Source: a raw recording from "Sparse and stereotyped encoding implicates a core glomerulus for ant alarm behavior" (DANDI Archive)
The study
The authors image odour-evoked calcium in the antennal lobe, the brain's first smell centre, of living clonal raider ants (Ooceraea biroi). They ask how alarm pheromones are represented across glomeruli, and how alike this is between individuals. Ants received alarm pheromones, general odorants or paraffin oil (negative control).

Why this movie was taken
It is one recording of many, from the general odorant experiment; it was not picked for what it shows and may be uneventful. A 55-day-old adult female worker (ObirOrco-QF2, 15xQUAS-GCaMP6s) received 48% 3-hexanone from 2.3 to 7.3 s. GCaMP6s is in olfactory sensory neuron axons and brightens as calcium rises. Right antennal lobe; up is lateral, right is anterior, though the picture may be rotated or mirrored. Left panel: fluorescence, dim planes brightened. Right panel: rise over the first two volumes (dF/F), black 0% or less, white +347%; falls are not shown. Maximum projection of 8 of 33 planes (35-140 µm deep), so depth is lost. 40 volumes, about 1.2 s apart, 0 to 47.18 s; 0.385 µm per pixel. Sideways movement was corrected; depth drift and bleaching were not. Movement can cause speckle, patches or bright edges in the right panel.

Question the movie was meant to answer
Does calcium in the antennal lobe change around the 3-hexanone stimulus, and if so where, when and for how long?

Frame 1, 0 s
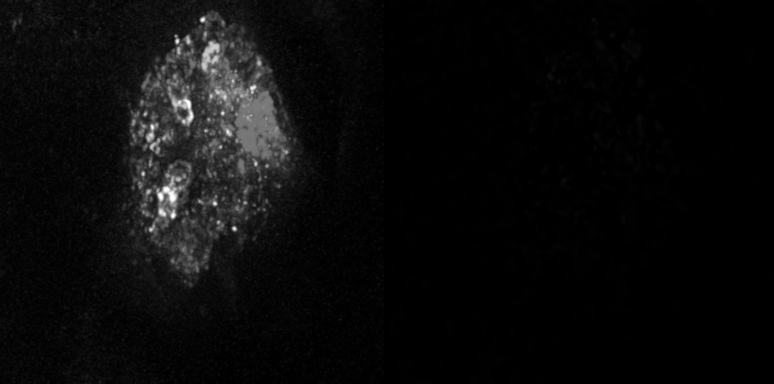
The antennal lobe is at rest, about two seconds before 3-hexanone reaches the antenna. Olfactory sensory neurons in the antenna carry odorant receptors that work with the co-receptor Orco, and their axons run through the antennal nerve into this lobe. There they sort into glomeruli, roughly 500 in this species from other work, and neurons sharing a receptor are thought to converge on the same one. When an odorant opens the receptor channels, spikes reach the axon terminals, voltage-gated calcium channels open, and transmitter is released onto projection neurons and local interneurons. GCaMP6s sits only in the sensory axons, so it reports this input rather than the lobe's output.

Resting fluorescence outlines the lobe as a granular neuropil, with several ring-like profiles that are probably glomeruli whose axon terminals are densest at the rim. A dense patch on the anterior side may be the incoming axon bundle; its flat signal looks clipped, so rises there could be hidden in the fluorescence view. The dF/F map is almost black, as expected because this volume is part of its own baseline. The test is whether the ketone recruits a few glomeruli or many, and how long their calcium stays raised.

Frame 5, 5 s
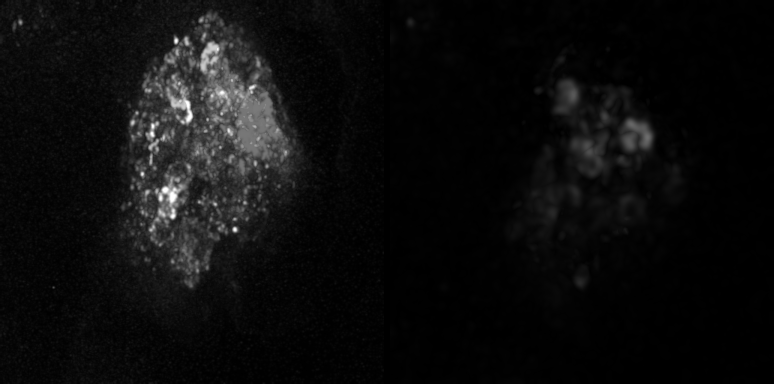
3-Hexanone is now driving calcium into the sensory axon terminals of a subset of glomeruli. An anterior glomerulus responds first, as a faint crescent at about 3.6 s, when the lateral and central ones are still at baseline. By 4.8 s it is the strongest, a horseshoe around a dimmer core, at roughly 75% above baseline; a lateral glomerulus and a central cluster have joined it at about 55%, with weaker, diffuse rises further medially. The horseshoe could mean uneven calcium or a core diluted by background; dividing by resting fluorescence largely cancels terminal density, so it does not itself show where terminals are densest.

The anterior responder overlaps the dense patch, so that patch probably also contains or covers a glomerulus, not just incoming axons; clipping masks much of its rise in raw fluorescence.

Several receptor types probably bind this ketone at 48%, with the anterior one perhaps most sensitive. Planes scanned before the odour arrived could also explain the staggered onset. Thin streaks near onset (2.4 s) largely fade as the glomeruli brighten, suggesting slight brain movement. When the same ant received ethylpyrazine, the lateral and central glomeruli stayed near baseline at this time while the anterior one rose. Airflow alone therefore does not explain the lateral and central responses, but the anterior one is not selective for the ketone.

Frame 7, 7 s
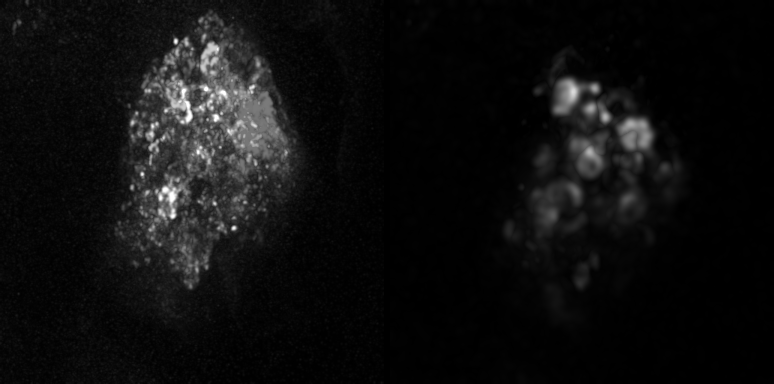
The sensory axons keep loading calcium for as long as 3-hexanone is present, and the response widens from a few glomeruli to a dozen or so scattered patches by about 7.3 s, just as the odour ends. The lateral glomerulus climbs steeply and now matches or slightly exceeds the anterior one, at roughly 140% against 130% above baseline. The anterior rise was fastest before 4.8 s and has since continued at about half that pace, while its horseshoe fills in. That slowing could mean receptor adaptation or presynaptic inhibition, but also detector clipping in the dense patch.

Between these two, small compact spots strengthen. The central cluster resolves into a ring, and broader rings emerge posteriorly and medially. The fluorescence view now brightens over the lateral and central responders and at the edge of the dense patch, while the texture of non-responding neuropil hardly changes, so the new bright profiles report calcium rather than displacement. Differences in rate span several volumes, so scan timing alone cannot explain them; receptors probably differ in sensitivity to this ketone, and GCaMP6s adds some lag. Much of the neuropil between responders stays dark, so input remains selective even at this high concentration.

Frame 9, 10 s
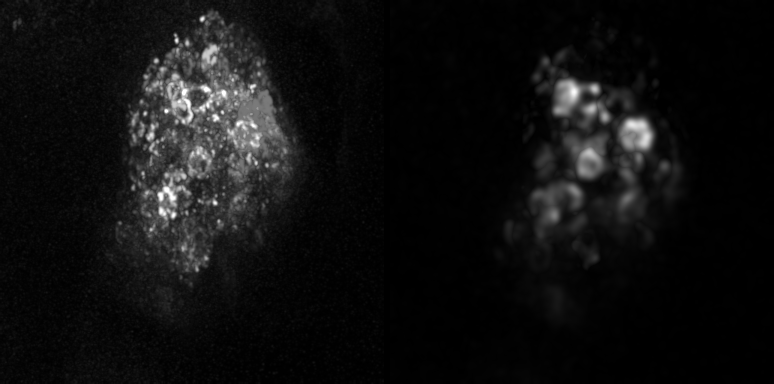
The sensory terminals stay loaded with calcium for at least two seconds after 3-hexanone ends. The lateral glomerulus peaks at about 8.5 s, at roughly 170% above baseline, and has dimmed slightly by 9.7 s, while the anterior and central ones gain another 10-15% and the same set stays active. Slow GCaMP6s decay probably explains part of this, with lingering odour or continued sensory firing adding to it.

Ring-like profiles now stand out in the fluorescence view where the lateral, central and anterior glomeruli respond. They emerged over the previous volumes in step with the calcium rise, while non-responding neuropil kept its resting texture, so they are mainly calcium-loaded terminals lighting up. For the same reason the dense patch seems to shrink: an anterior glomerulus beside or beneath it becomes bright enough to show through.

A small brain movement is added at 9.7 s, when the quiet neuropil also changes a little and speckle appears along the lateral-posterior edge, away from the main responders. That speckle should not be counted as new input, and small gains at this one volume are less certain.

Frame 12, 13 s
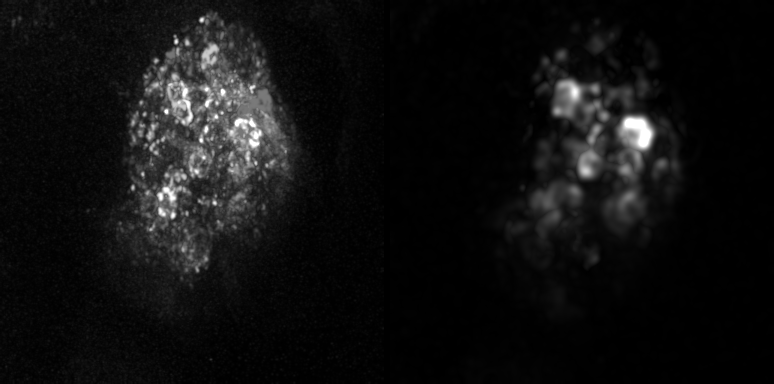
The 3-hexanone response is now uneven: about six seconds after the odour ended, the anterior glomerulus still carries high calcium while several others slowly unload. The posterior ring fades gradually and the diffuse signal around the central glomerulus weakens, as expected when receptor drive stops, terminals clear calcium and GCaMP6s decays. The lateral glomerulus falls only a little.

The anterior terminals creep up to about 12 s, then jump by roughly a quarter at 13.3 s until part of their rim reaches the top of the dF/F scale. Rings just medial to them strengthen in the same volume. Late firing from lingering ketone, or release from presynaptic inhibition, could do this, but a depth shift is at least as likely: the quiet neuropil also changes texture and speckle appears near the lateral edge. Prolonged anterior calcium is therefore well supported, but a second surge is not.

A short streak brightens between the lateral and central glomeruli at 11-12 s. Quiet neuropil had by then returned close to its earlier pattern, so this streak could be a late-responding set of terminals rather than displacement; the movie does not yet decide.

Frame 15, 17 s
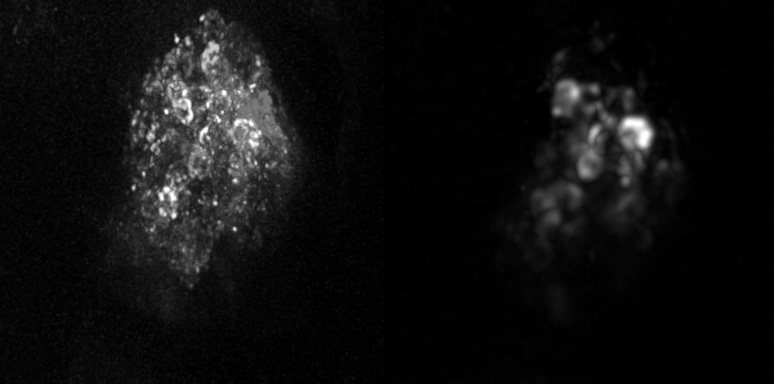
Nearly ten seconds after 3-hexanone ended, the sensory terminals are still unloading calcium. The lateral and central glomeruli have lost about a quarter and a seventh of their 13 s signal, and the posterior ring remains raised. The medial ring looks much weaker than at 13 s, but that volume was briefly inflated by movement; against 12 s it has lost only about a sixth. The anterior glomerulus keeps the highest calcium. Its core dims by 17 s, but part of its rim stays at the top of the dF/F scale, which could hide a slow decline there.

GCaMP6s decay alone probably cannot explain so long a tail. In fly sensory axons, calcium in most glomeruli returns to baseline within a 20 s recording [PMC5960692], but strong odour pulses prolong firing there, through lingering odour or slow intracellular signalling [PMC4994068]. Slow release from receptors or slow calcium clearance could also contribute, and this movie cannot separate them.

The curved band between the lateral and central glomeruli keeps strengthening while its neighbours fade. Late-responding terminals or a glomerular rim drifting into the imaged planes could both do this. The ring medial to the anterior glomerulus brightens at about 16 s and then breaks up as the central glomerulus also changes abruptly, so neither change is secure evidence of new input.

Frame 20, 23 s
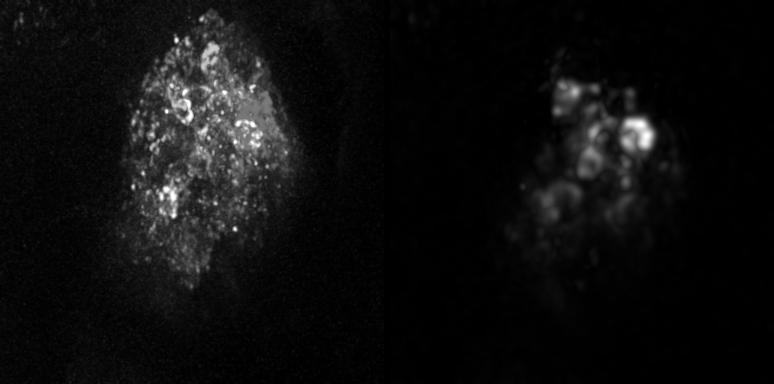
About 16 s after 3-hexanone ended, the sensory terminals are still slowly clearing calcium, and the same glomeruli remain active. The lateral glomerulus dims steadily, the central one fades most in its core and so looks more clearly ring-shaped, and the posterior ring weakens slightly. The anterior glomerulus still holds by far the most calcium, with part of its rim near the top of the dF/F scale, so a modest decline there could be hidden.

A tail this long again points beyond GCaMP6s decay, perhaps to lingering ketone, continued firing or slow calcium clearance in the axons.

The curved band between the lateral and central glomeruli behaves differently: it reaches its maximum near 19 s, more than ten seconds after its neighbours peaked, and only then begins to fade. Its volume-to-volume flicker may come from movement, but the slow rise and fall do not follow the changes in quiet neuropil, so a late-loading set of terminals is possible. Gradual depth drift could mimic this, so it is a candidate recruit, not a secure one. Speckle around the lateral edge at about 21 s coincides with a brief change in the resting texture and largely clears within a volume or two, so it is probably movement.

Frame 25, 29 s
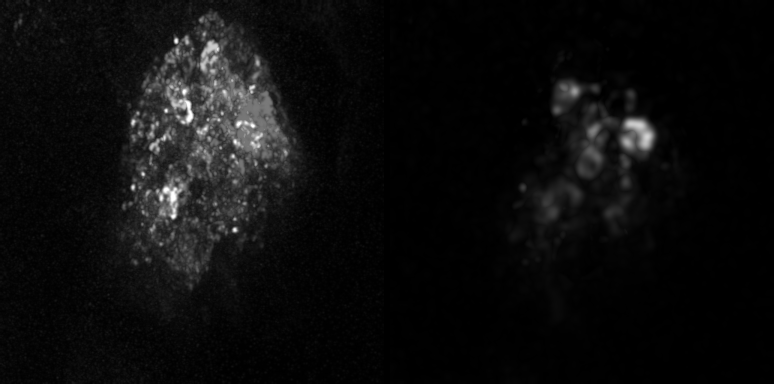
About 22 s after 3-hexanone ended, the sensory terminals are still unloading calcium, and the anterior glomerulus is now clearly part of the decline. Its rim, at the top of the dF/F scale until about 24 s, drops below that ceiling by 29 s and its interior dims, so its decline can be followed directly; it has lost about a fifth of its signal since 23 s and remains the most active. The lateral, central, posterior and medial responders each lose roughly a quarter to a third over the same six seconds. The posterior ring and medial signal look faint because they started small, not because they recover faster. The curved band fades too, and no new glomerulus joins convincingly.

This shared, smooth decline fits waning receptor drive plus slow calcium clearance, with no sign of renewed firing. Uncorrected bleaching could exaggerate it a little.

The anterior rim brightens briefly at 24 s and returns within one volume, which probably reflects movement. Small spots by the posterior edge strengthen slightly around 27 s but stay too weak to count as new input.

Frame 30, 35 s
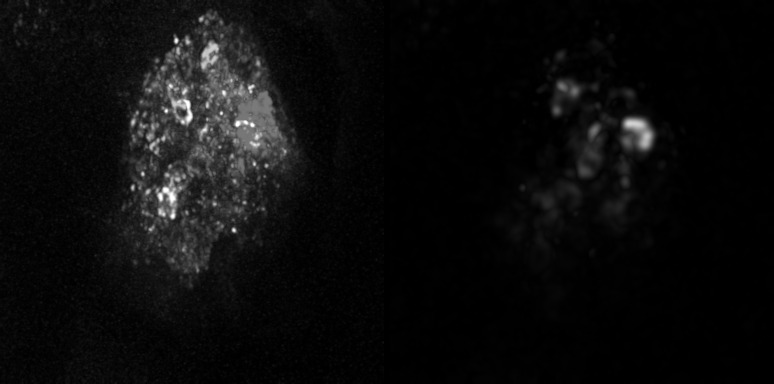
The sensory terminals continue to empty of calcium about 28 s after 3-hexanone ended, and the order of activity is preserved: the anterior glomerulus remains highest, followed by the lateral and central ones, while the posterior and medial signals are faint. Relative to their own peaks, however, the lateral, central, posterior and medial responders have all fallen to about a third, so they are clearing calcium on a similar schedule from different starting heights. The anterior glomerulus is the exception, still at a little over half its peak. It loses signal mainly from its interior, leaving an arc of rim well above baseline at 35 s. The slow decline again fits waning receptor drive and slow calcium clearance, with bleaching possibly adding to it.

At 34-35 s the central ring blurs, the curved band thins and the lateral glomerulus is reduced to spots, and a small resting ring beside it stands out more. Quiet neuropil keeps its texture, so this is probably the responders fading back toward the resting pattern; a small depth change could add to it but is not needed. Rings in the dF/F map may reflect less background at the rim or uneven calcium rather than terminal density.

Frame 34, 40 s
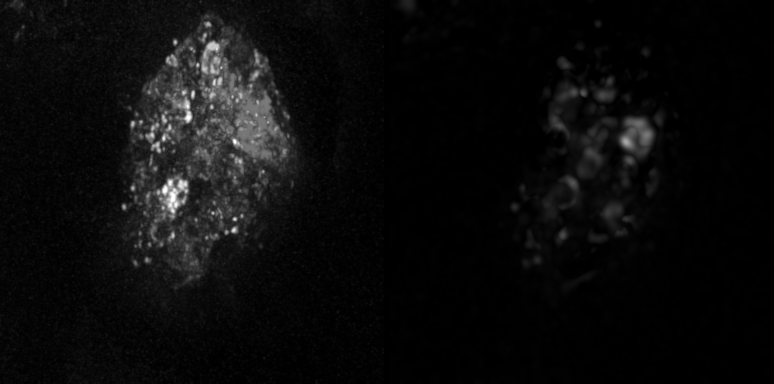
The sensory terminals probably go on emptying of calcium, but from about 39 s brain movement hides the decline. Until 38 s the pattern is the familiar one: the anterior glomerulus stays clearly the most active, more than 30 s after 3-hexanone ended, while the lateral one dims. Then the resting anatomy changes throughout the lobe. The small ring beside the lateral glomerulus breaks open, the posterior-medial ring becomes a beaded cluster, and the bright arcs within the dense anterior patch largely disappear, so different planes through the same glomeruli have probably entered view.

Spots and crescents appear across the dF/F map at the same time. One crescent lies against the reshaped posterior-medial cluster, where displacement alone would create an apparent rise, so these are not secure evidence of new input. The lateral glomerulus's sudden diffuseness and the anterior one's fuller, dimmer profile are equally uncertain as calcium changes. Residual anterior calcium remains credible because it persists through the shift.

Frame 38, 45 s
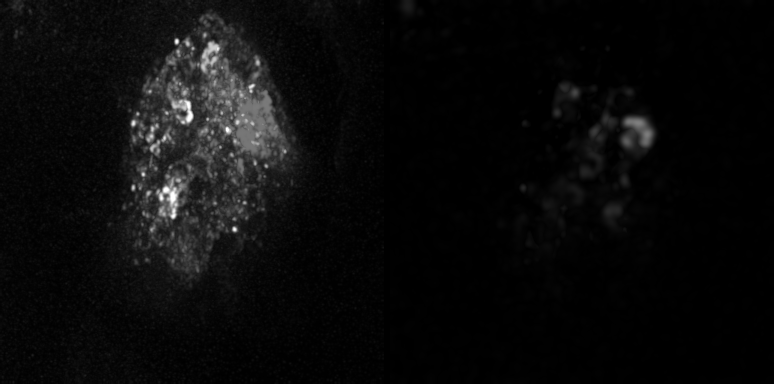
The brain appears to settle back toward its earlier depth, and the sensory terminals prove to have gone on emptying of calcium. The small resting ring beside the lateral glomerulus gradually closes again by 45 s, while the scattered spots and the crescent against the posterior-medial cluster fade over the same few volumes. This strengthens the earlier view that they came from displacement rather than new input.

About 38 s after 3-hexanone ended, the anterior glomerulus still holds clearly raised calcium. Its profile loses the extra brightness of 40 s and returns to the horseshoe around a dimmer core seen during the odour, with a rim that changes little from 42 s. The same axon terminals therefore probably remain loaded; bleaching would only lower this signal. The lateral glomerulus is down to a few weak spots and the central one to a faint ring, so recovery is much further along there. Whether the anterior axons still fire or simply clear calcium slowly remains unresolved.

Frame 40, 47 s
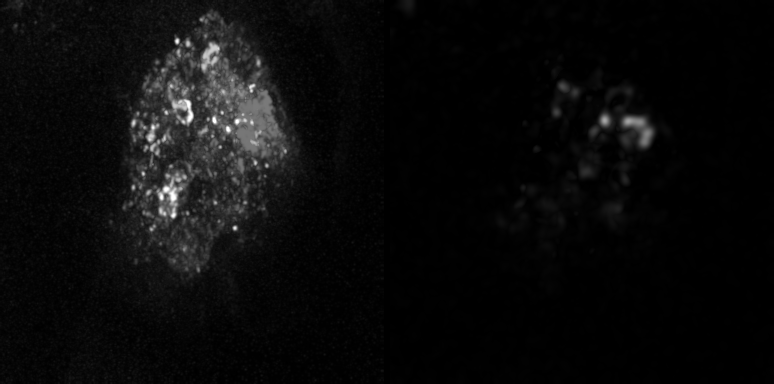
The recording ends with the sensory terminals still not fully recovered: about 40 s after 3-hexanone ended, the anterior glomerulus keeps about a third of its peak calcium, while the lateral one is down to spots and the lateral, central, posterior and medial responders are all near a sixth of theirs. The anterior rim splits into two bright segments and its interior dims.

Compact puncta brighten beside the dense patch, most clearly at 47 s, and a faint ring appears just lateral to the anterior glomerulus. Local axonal calcium could do this, but a small depth change is more likely, because the texture around the lateral glomerulus sharpens at the same time; with no later volumes, this cannot be tested.

Overall, calcium rose in a selective set of glomeruli soon after odour onset, led by the anterior one. Most responders then decayed in parallel, and the anterior one more slowly. In a second 3-hexanone trial of this ant the anterior glomerulus again led and outlasted the others, but fell to about a tenth of its peak by 47 s. With ethylpyrazine it rose too and hardly recovered, while the lateral and central ones barely responded. The long tail is therefore a habit of the anterior input rather than a mark of lingering ketone alone; continued firing, slow clearance or depth drift at the dense patch could produce it. Without the paraffin control, its dependence on odour remains uncertain.

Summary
Olfactory sensory neurons carry odour information from the antenna to antennal-lobe glomeruli, where calcium in their axon terminals drives transmitter release; GCaMP6s reports this input. The lobe was quiet until 3-hexanone arrived at 2.3 s. An anterior glomerulus responded by about 3.6 s, a lateral glomerulus and central cluster by 4.8 s, and around a dozen scattered patches by 7.3 s, leaving much neuropil dark. The lateral glomerulus peaked near 8.5 s, just after odour offset, at roughly 170% above baseline. The lateral, central, posterior and medial responders then unloaded in parallel, to about a third of their peaks by 35 s and a sixth by 47 s. The anterior glomerulus peaked later, stayed near the top of the scale until about 24 s and still held about a third of its peak at 47 s. Brain movement complicates several moments, especially 13, 21 and 39-42 s. The rings that appear in the fluorescence view from about 7 s arise while quiet neuropil is unchanged, so they are calcium-loaded terminals rather than displaced tissue.

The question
Yes: calcium rises in a selective set of glomeruli, so the movie answers where and when fairly clearly, but duration only partly. The 0 s frame shows rest; 3.6-7.3 s shows recruitment during the odour; 10 s shows the broad response outlasting it. The 23 and 35 s frames show uneven recovery, and 47 s shows the anterior glomerulus still raised. Because the resting anatomy at 47 s again largely resembles 0 s, that residue is unlikely to be just displacement. Its end lies beyond the recording. A second 3-hexanone trial in this ant repeats the order and the anterior tail, though the tail shrinks to a tenth of its peak. With ethylpyrazine the lateral and central glomeruli barely respond, so their response depends on the odour, whereas the anterior one responds to both. The paraffin control is not shown, and unseen planes, clipping, bleaching and depth drift limit counts and decay times.

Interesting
1. One glomerulus recovers differently: most responders share a decay, reaching half their peak about 20 s after odour offset, while the anterior one takes about 30 s. With ethylpyrazine it hardly recovers at all, so lingering ketone alone is a poor explanation; its axons may keep firing or clear calcium slowly. Moderately sure; clipping, maximum projection and depth drift could distort rates. Test with paraffin trials, lower concentrations, a photoionisation detector for lingering odour, and antennal recordings.

2. Response order changes: the anterior glomerulus leads, then the lateral one matches or exceeds it by 7.3 s, and the repeat trial shows the same crossover. This could reflect receptor sensitivity, adaptation or presynaptic inhibition. Sure of the sequence, unsure of the cause, because clipping may flatten the anterior rise. Test with faster scanning at lower laser power, a concentration series and GABA receptor blockers.

3. A curved band between the lateral and central glomeruli loads late, peaking near 19 s when its neighbours are fading. It may be a delayed set of terminals, or a rim drifting into the imaged planes; the repeat trial does not show it, so I am unsure. Test with repeat trials, full-depth volumes and a calcium-insensitive axonal marker, which would also show whether the anterior horseshoe reflects where terminals lie or where they load calcium.

